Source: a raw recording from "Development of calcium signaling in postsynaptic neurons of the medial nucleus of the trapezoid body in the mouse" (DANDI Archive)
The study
The medial nucleus of the trapezoid body (MNTB) is an auditory brainstem relay of glycinergic neurons, each driven by a giant glutamatergic synapse, the calyx of Held. The authors image calcium in slices from mice aged one day to three weeks, spanning hearing onset at about day 12, while giving receptor agonists or trains of electrical stimuli.

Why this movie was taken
It is one of many recordings made to compare receptor-driven calcium signalling across ages. This slice is from a male mouse at postnatal day 21; DHPG, an agonist of group I metabotropic glutamate receptors, was applied, but its time and dose are not stored. Widefield GCaMP fluorescence brightens as calcium rises. Left: fluorescence, fixed contrast, not corrected for bleaching. Right: smoothed dF/F against the first 40 s, roughly corrected for bleaching; dark grey is no change, black -6.2%, white +18.7%. Background was not subtracted and motion not corrected: paired light and dark edges suggest tissue movement, slowly darkening cells may be bleaching, and horizontal bands or uniform shifts may be optical. 100 frames, every second raw frame, about 6 s apart, 0 to 594.9 s; pixels binned 4x4. Scale not recorded; the picture may be rotated or mirrored. The recording was not chosen for what it shows and may be uneventful.

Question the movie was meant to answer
Does calcium in MNTB neurons at this age change when DHPG is applied, and if so, in which cells, when and how?

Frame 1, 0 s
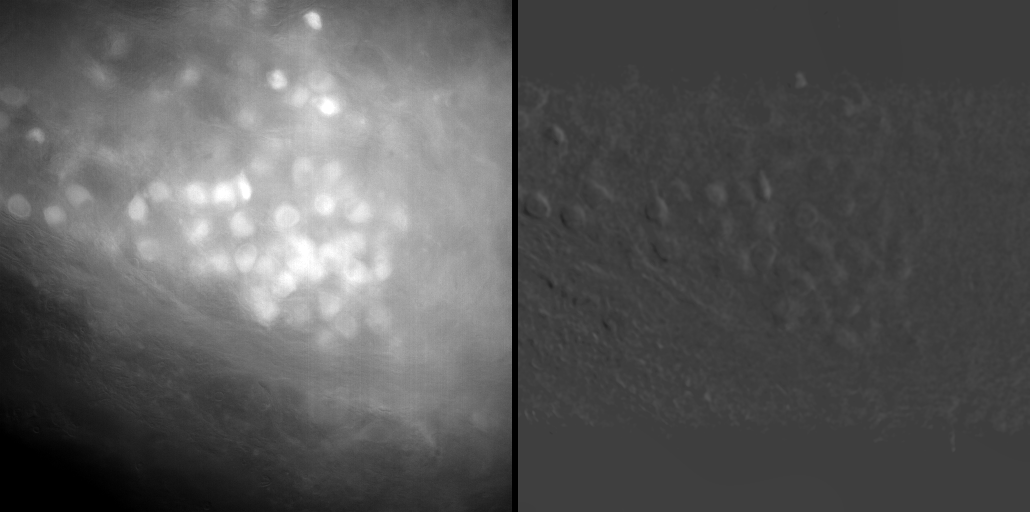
The MNTB's principal neurons sit here as a cluster of compact, round GCaMP-filled somata, with more scattered cells at its edges; the streaked, cell-poor tissue flanking it is probably myelinated fibre tract. In the auditory brainstem, each principal neuron normally receives one calyx of Held, whose glutamate opens AMPA receptors and drives precisely timed spikes, and the neuron then delivers glycinergic inhibition to its targets. The calyx itself cannot be made out here.

DHPG bypasses that fast synapse. Group I receptors (mGluR1 and mGluR5) typically couple through Gq to phospholipase C, making IP3 that releases calcium from the endoplasmic reticulum; cation entry or depolarization can add to it. By P21, over a week after hearing onset, this pathway may have weakened or been retained, and that is what is being tested.

The neurons now appear close to resting calcium, with dF/F near zero across the cluster. A few somata are faintly above baseline, but several near the fibre-rich border carry paired light and dark edges, which fit slight tissue movement better than calcium release. Resting brightness differs widely between cells, reflecting indicator expression, depth or overlap as much as calcium, so it does not identify the more active neurons.

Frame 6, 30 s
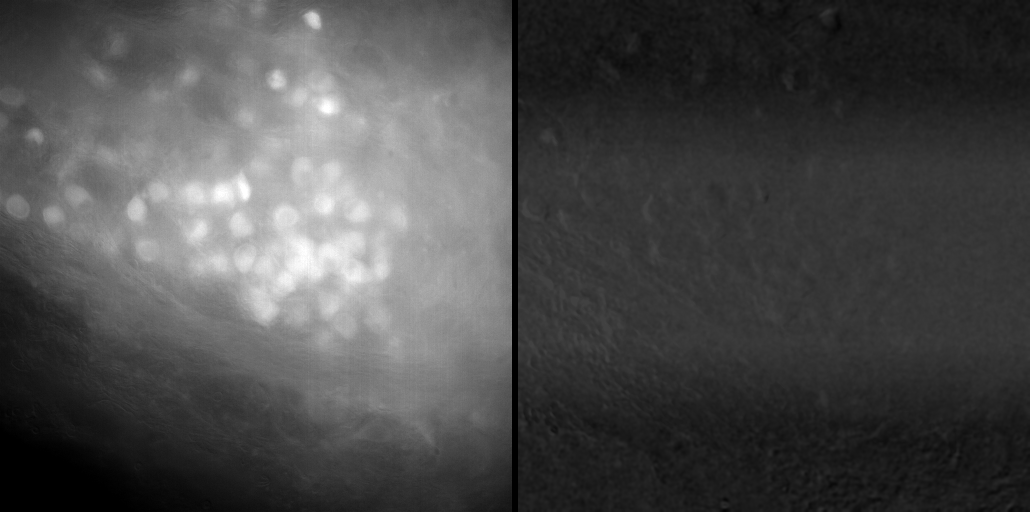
The MNTB neurons stay near resting calcium through these 30 s: no soma brightens on its own, and the cluster keeps the same pattern of bright and dim cells. This quiet is plausible in a slice, where the calyces have probably lost their drive from the cochlea and cochlear nucleus. Brief single-spike transients could still pass unseen with frames 6 s apart.

The faint excess in some somata at the start fades within about 12 s without returning, and the edges of cells near the fibre tract later show weak opposite contrast. That fits slight settling of the tissue, perhaps with some bleaching, better than calcium being cleared. The bands along two opposite edges of the field that flip between lighter and darker cross neurons and fibres alike, so they are optical rather than cellular. At 30 s the middle of the field dims as well, by nearly 3% in somata and the tissue between them and slightly more in the tract. A fall shared like this also fits illumination better than calcium.

This interval falls within the 40 s baseline, so values near zero are partly built in. It offers a reference for a later DHPG response, with no sign yet of store release.

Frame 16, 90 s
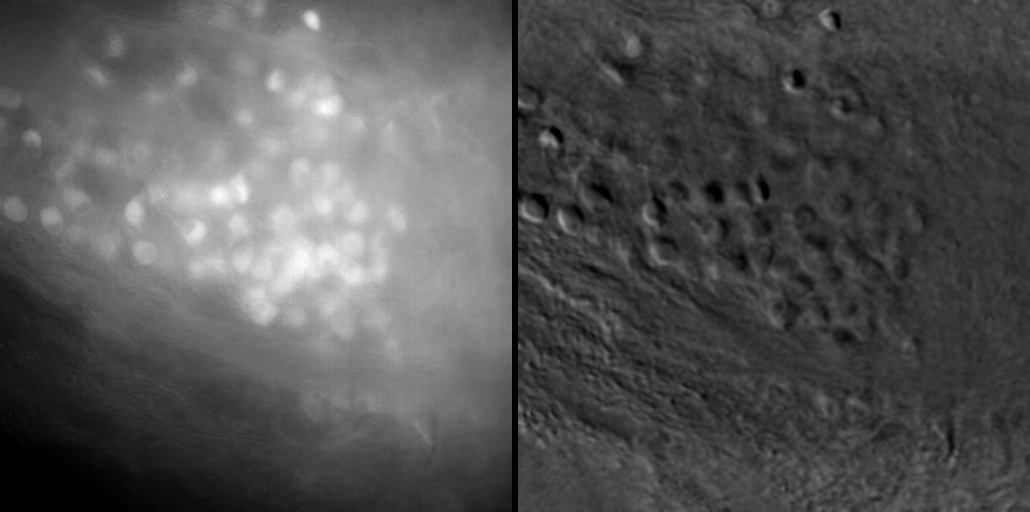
The MNTB neurons give no convincing sign of calcium release in this interval; the slice itself is moving. From about 42 s, and more strongly by 72 to 90 s, somata gain light edges on one side and dark edges on the opposite side. The neighbouring fibres gain the same relief, and the outlying cells beside the tract have shifted slightly in the fluorescence view. Store release through mGluR1 or mGluR5 should instead fill a soma with signal and would not displace fibres in step.

Several neurons in the cluster now look darker across much of the soma, and some have blurred. They are probably leaving the focal plane, with bleaching possibly adding to it; a true fall in calcium cannot be excluded but would be hard to separate. One outlying cell at the far side from the tract looks brighter, but its dark-edged surroundings fit a focus change too.

The drift could come from slice relaxation or solution flow, so it does not date DHPG's arrival, and it could hide a small response.

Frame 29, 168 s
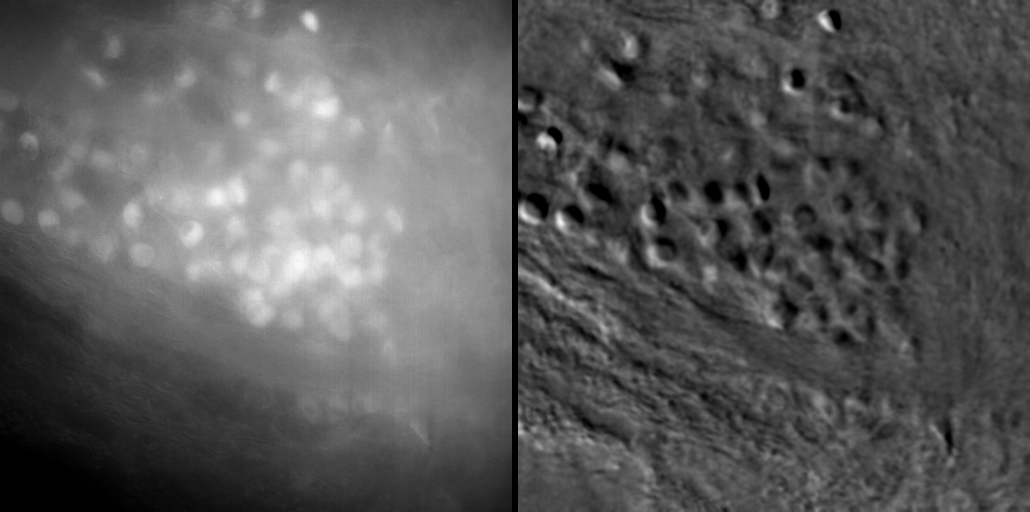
The MNTB neurons still show no recognisable DHPG response; the slice keeps creeping, apart from one slight step back at 156 to 162 s. The paired edges on somata and tract fibres deepen from 90 to 168 s, by which time the cluster has moved by roughly a quarter to a third of a soma's width. The scattered cells beside the tract have moved further than those at the opposite end of the cluster, so the tissue is probably stretching, rotating or tilting as well as sliding. Receptor-driven release would not displace cells and axons together.

Many clustered somata keep darkening gradually. Movement out of focus or off their baseline positions, with some bleaching, explains this more simply than a shared fall in calcium. One neuron near the tract-side end of the cluster now shows a sharper rim around a dimmer centre, probably cytoplasmic GCaMP around a nucleus coming into focus.

A compact patch at the cluster's tract-facing border slowly brightens without an obvious dark partner. A small calcium rise there is possible, but its pace matches the drift. The darkening at 132 s is confined to straight bands along two opposite edges of the field, crosses cells and fibres alike and is gone by 138 s, so it is optical.

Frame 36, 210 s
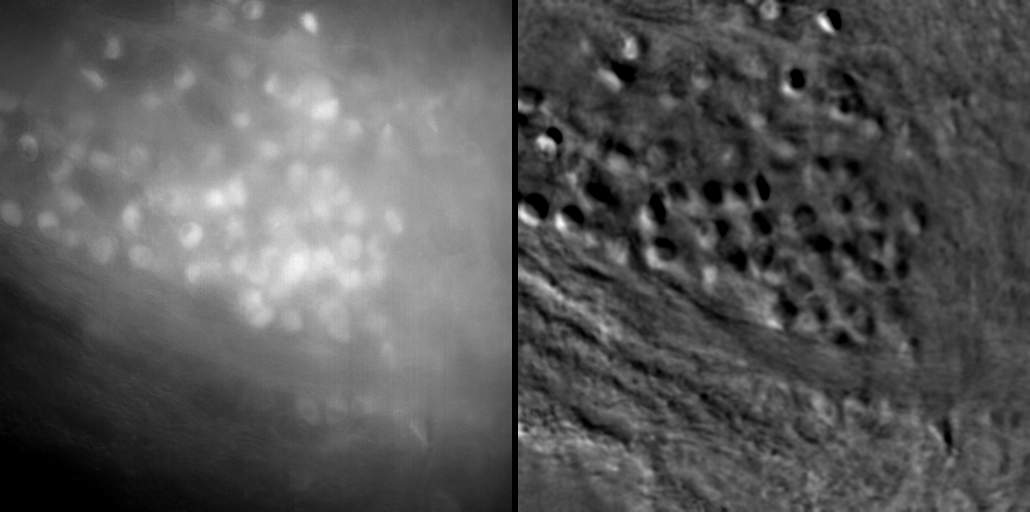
The MNTB neurons remain without a recognisable DHPG response through 210 s: no soma brightens abruptly, oscillates or passes a rise to its neighbours. In other neurons, store release through group I receptors usually appears as a transient or plateau developing over seconds, which sampling every 6 s should catch if it were large and lasting. Without the application time, this quiet could mean either that the drug has not arrived or that these P21 cells respond weakly.

Clustered somata darken only slightly further, while cells and tract fibres keep the same paired edges and go on creeping together at much the same pace as before. Lasting dimming fits cells held off their baseline position or focus, plus bleaching; a modest fall in calcium cannot be separated from these.

The patch at the tract-facing border still gains a little on its surroundings, in step with the creep. With no distinct onset or decay, it remains weak evidence for a calcium rise.

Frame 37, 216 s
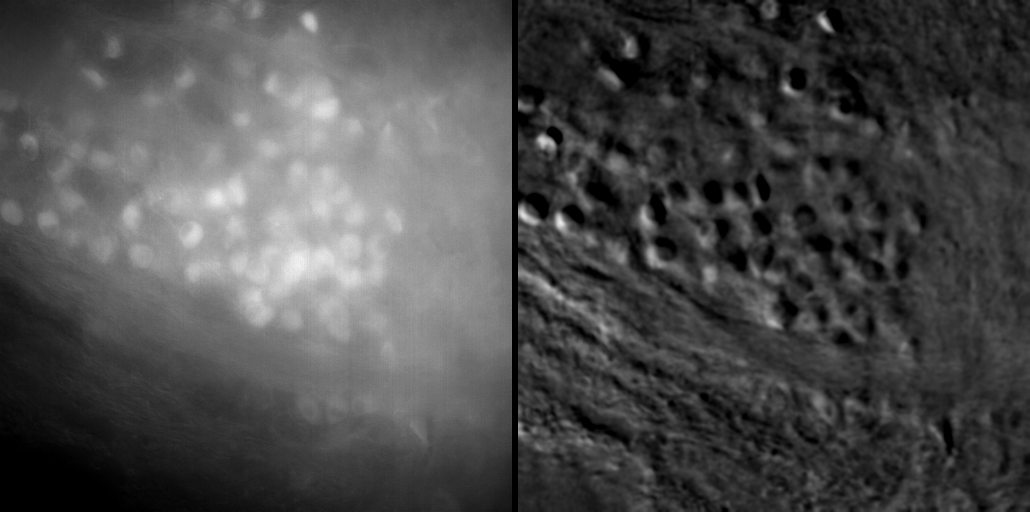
The MNTB neurons give no sign of a calcium response between 210 and 216 s. dF/F drops within one 6 s step, but mostly in straight bands along two opposite edges of the field, where neurons and cell-poor tissue darken together. Through the middle the fall is only about 1% in somata, the tissue between them and the nearer part of the fibre tract, and each cell keeps its contrast against its neighbours. A drug acting through mGluR1 or mGluR5 should favour cells that carry the receptors, wherever they lie, and would more likely raise calcium than lower it in neurons and myelinated fibres together. The bands are optical, as at 132 s, and a dip in illumination is the simpler cause of the smaller fall between them, although one frame cannot show whether it will reverse.

The paired edges on somata and fibres stay nearly as they were, so the slice has barely moved. The patch at the tract-facing border dims with everything around it but remains brighter than its surroundings, which adds nothing to the case for a local calcium rise.

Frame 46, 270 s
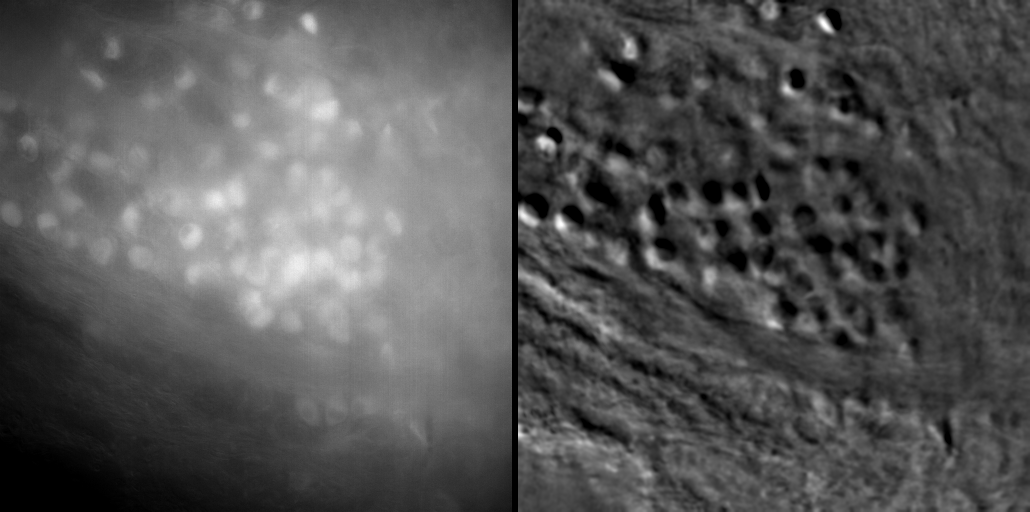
The MNTB neurons still show no sign of calcium release between 216 and 270 s: no soma rises on its own, and the same cells stay bright or dim relative to their neighbours. The dark bands at the field's edges largely lift by 222 s, but at that moment the rest of the field dims further, with most of the fall through the cluster coming then. Somata lose no larger a fraction (about 5% from 210 to 228 s) than the tissue between them or the tract (about 6%). From 234 to 258 s roughly half of this returns, again in all of them. Such a shared loss and recovery fits a change in illumination or optics better than a calcium change in the principal neurons, and the lift should not be read as a slow DHPG rise.

Somata and tract fibres also rock together by a few hundredths of a soma's width, first back along the drift near 228 s, then forward by 258 s, with little net creep. The darkened neurons do not regain their baseline signal, as expected if they remain displaced or out of focus. The tract-facing patch keeps its contrast through these changes. A large, lasting response should be recognisable here, but a weak one in the displaced cells could still be missed.

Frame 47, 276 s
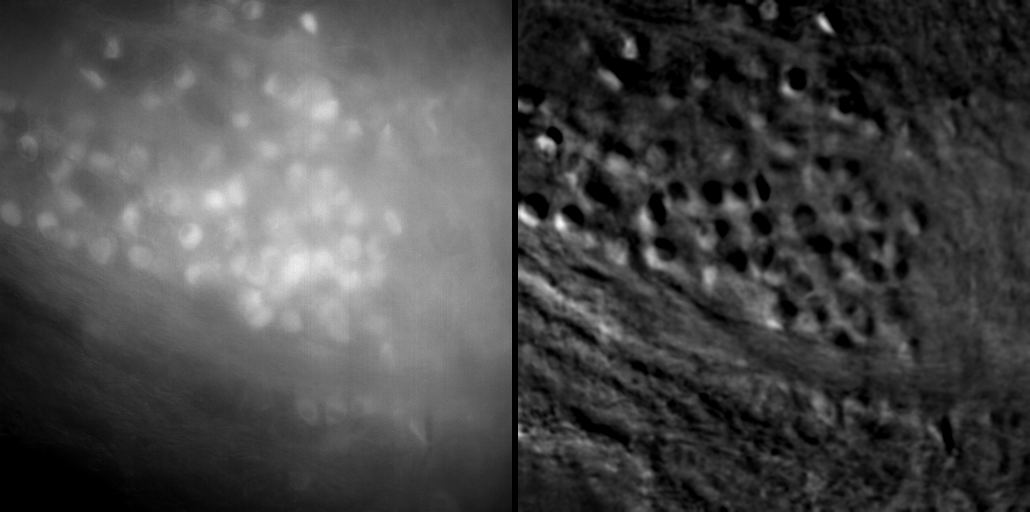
The MNTB neurons did not visibly change their calcium between 270 and 276 s. dF/F falls within one 6 s step, but mainly in two straight bands along opposite edges of the field, while the strip between them changes little. Bright outlying cells and dim fibres inside the bands lose signal together; dim fibres and bright clustered somata outside them are nearly spared, and each soma keeps its contrast against its neighbours. The loss therefore follows position in the image, not cell type or brightness. Signalling through mGluR1 or mGluR5 should instead act on receptor-bearing neurons wherever they lie, and most likely raise their calcium. An optical or camera effect is the simpler reading. One frame cannot show whether it will reverse, as the bands at 216 s did.

The paired edges on somata and fibres barely move, so the slice has not lurched. The tract-facing patch lies in the spared strip and keeps its contrast, which is not evidence of store release.

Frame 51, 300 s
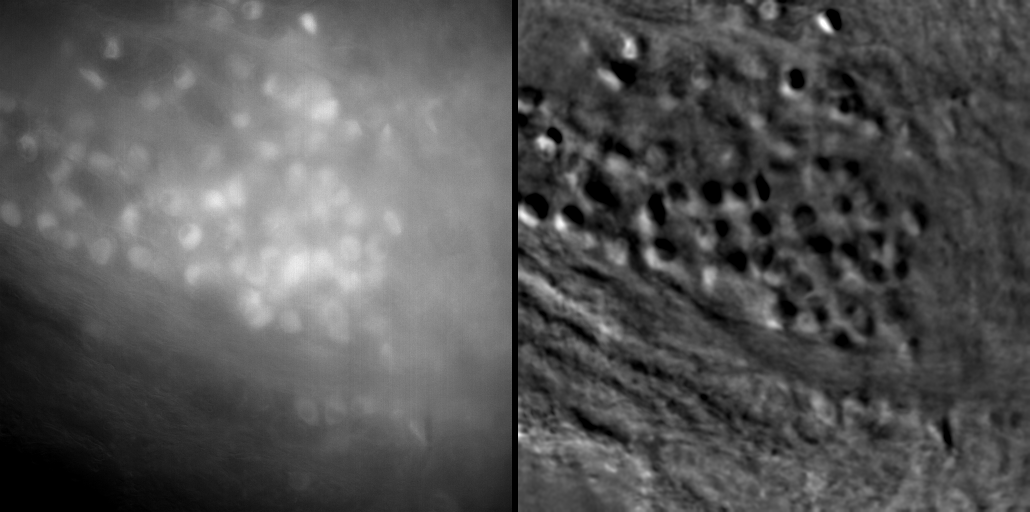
The MNTB neurons still show no calcium response to DHPG between 276 and 300 s: each soma keeps its contrast against its neighbours, and none brightens or oscillates on its own. The dark bands of 276 s are gone by 282 s, in the outer neurons and the outer part of the fibre tract alike. Through the middle of the cluster, which the bands spared, dF/F only wavers by about half a percent. That settles the question left open at 276 s in favour of a brief optical or camera effect. Calcium handling in the principal neurons should not follow straight bands across the image.

The darkened somata stay dark and the tract-facing patch keeps its contrast, while the paired edges barely change, so the slice is creeping only slowly. In these steadier conditions, a large and sustained rise through mGluR1 or mGluR5 should have been visible. A weak one, or a drug not yet arrived, remains possible.

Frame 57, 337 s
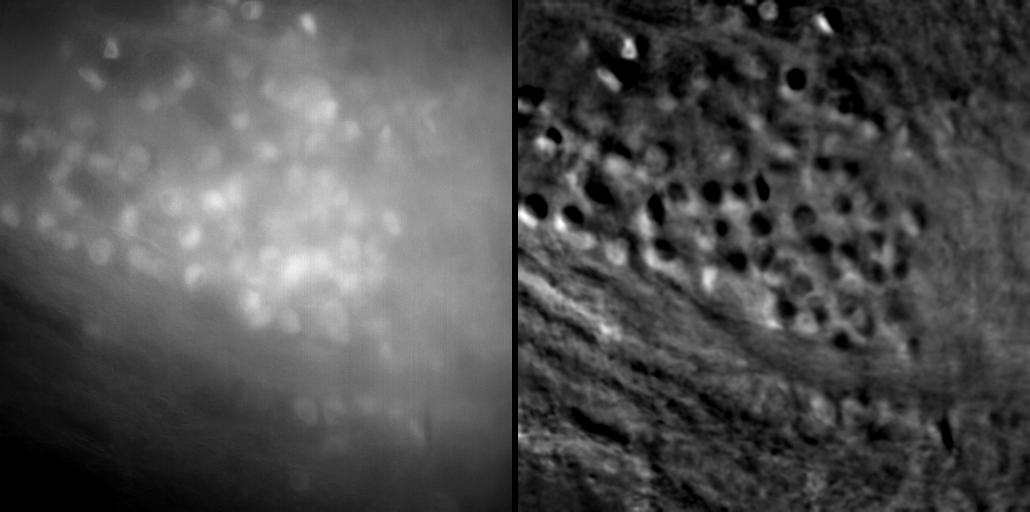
The MNTB neurons show a slight shared lift between 318 and 330 s, but nothing that marks it as a DHPG response. dF/F rises by about 1 to 1.5% across the cluster, the tissue between cells and the fibre tract, mostly at 324 s, and is held through the middle at 337 s. The bright somata gain no larger a fraction than the tissue between them or the myelinated tract, whereas release through mGluR1 or mGluR5 should begin in receptor-bearing neurons. A partial return of the light lost earlier is the simpler cause, although a weak diffuse response cannot be ruled out.

No clustered soma rises alone, and the darkened cells keep their outlines. One outlying cell far from the tract does gain on its surroundings, but it also grows crisper as the slice creeps, as expected of a cell coming into focus.

At 337 s the straight bands along opposite edges of the field darken again and spare the strip between them, the pattern of 276 s, so this is optical. The tract-facing patch remains bright without an abrupt onset. Group I receptor coupling to calcium may be weak at P21, but without the application time this cannot be established.

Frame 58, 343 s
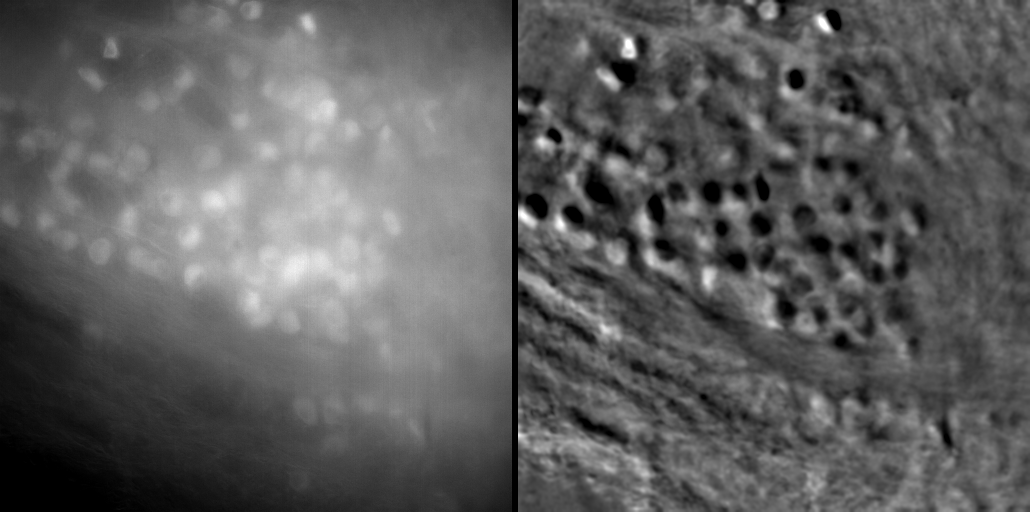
The MNTB neurons did not visibly change their calcium between 337 and 343 s. The dark bands along the field's edges vanish within one 6 s step, returning signal to outer cells and outer tract fibres alike, while the clustered somata, which they spared, keep almost the same level and contrast. This repeats the quick reversal after 276 s, so a brief optical or camera effect remains the best explanation. A rebound confined to straight bands is not what release through mGluR1 or mGluR5 in the principal neurons should look like.

A few outlying cells regain dark edges beside their light ones, most clearly the brightest of them. They lie inside one of the bands, where the tissue around them had sunk toward the display's darkest level, so no movement or calcium event is needed to explain it. The shared lift of 324 to 330 s persists through the cluster. The tract-facing patch keeps its contrast with the nearby cells, again without an onset that could mark DHPG's arrival.

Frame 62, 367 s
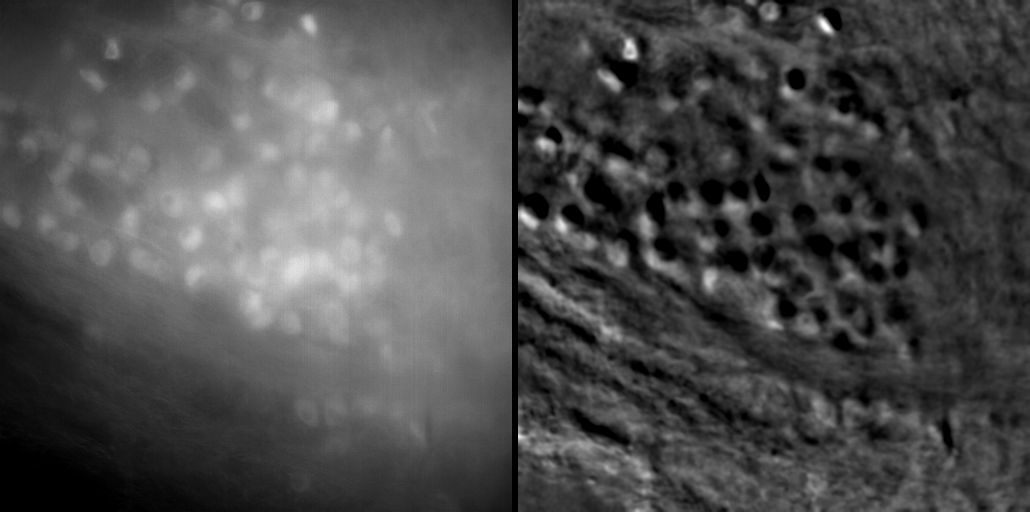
The MNTB neurons still show no DHPG-like calcium rise; instead, signal declines across the slice. The shared lift of 324 to 343 s is lost at once at 349 s, and dF/F keeps falling through 355 and 367 s in somata, the tissue between them, the fibre tract and the cell-poor margin beyond the cluster, where the even darkening is clearest. This is slower than the one-frame bands at 276 and 337 s and includes the middle of the cluster, so it more closely resembles the shared decline at 216 to 228 s. A change in illumination or optics is more likely than neurons and cell-poor tissue lowering calcium together; bleaching that the rough correction misses could add to it.

Most of the slice also backs up partway along its earlier drift from 355 s, while its slower sideways creep continues, together less than a tenth of a soma's width. The similar rocking near 228 s also came with dimming, so a small mechanical or bath-level disturbance may lie behind both. No soma brightens against the decline, and the tract-facing patch dims with its surroundings. Large release through mGluR1 or mGluR5 remains unlikely here, but a weak rise could be masked.

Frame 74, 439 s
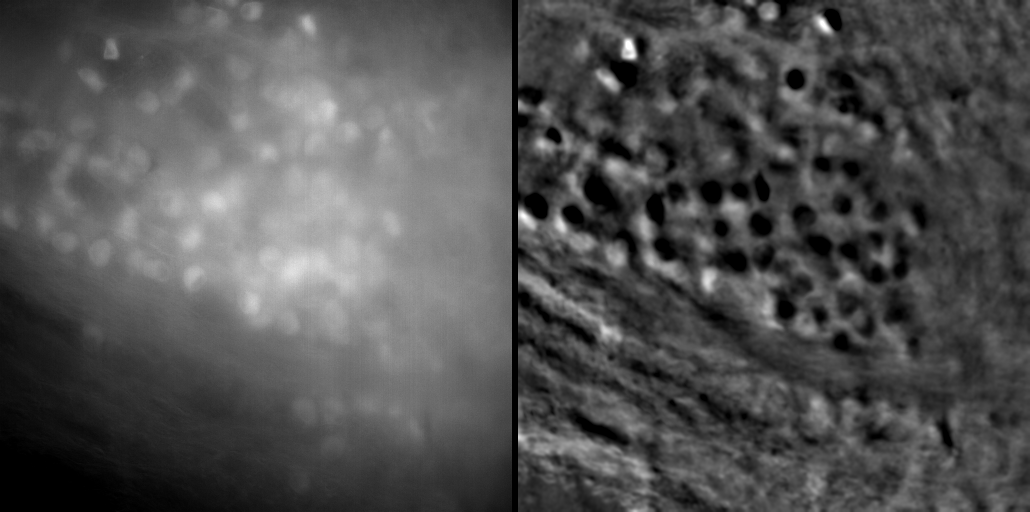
The MNTB neurons still show no recognisable DHPG response between 367 and 439 s. The shared decline continues to about 385 to 391 s, by then about a tenth of the signal present at 343 s, and it is no greater in somata than in the tract or the cell-poor margin. It then partly lifts from 397 to 433 s and eases again by 439 s. Bright somata regain no larger a fraction than the tissue between them, so the lift should not be mistaken for a slow rise through mGluR1 or mGluR5. A reversal also weakens bleaching as the cause and favours illumination or broad optics. The slice slides about a tenth of a soma's width forward again during the recovery and slips partly back at 439 s, so movement and brightness change together and may share a mechanical cause.

Some cells outside the dense cluster change appearance: one far from the tract loses its rim-and-centre detail and looks more filled, several near the cluster's end blur, and a faint ring-like cell becomes clearer within the tract. Because some cells soften as others emerge, a small focus shift or tilt is likelier than calcium release. The tract-facing patch shows no separate onset.

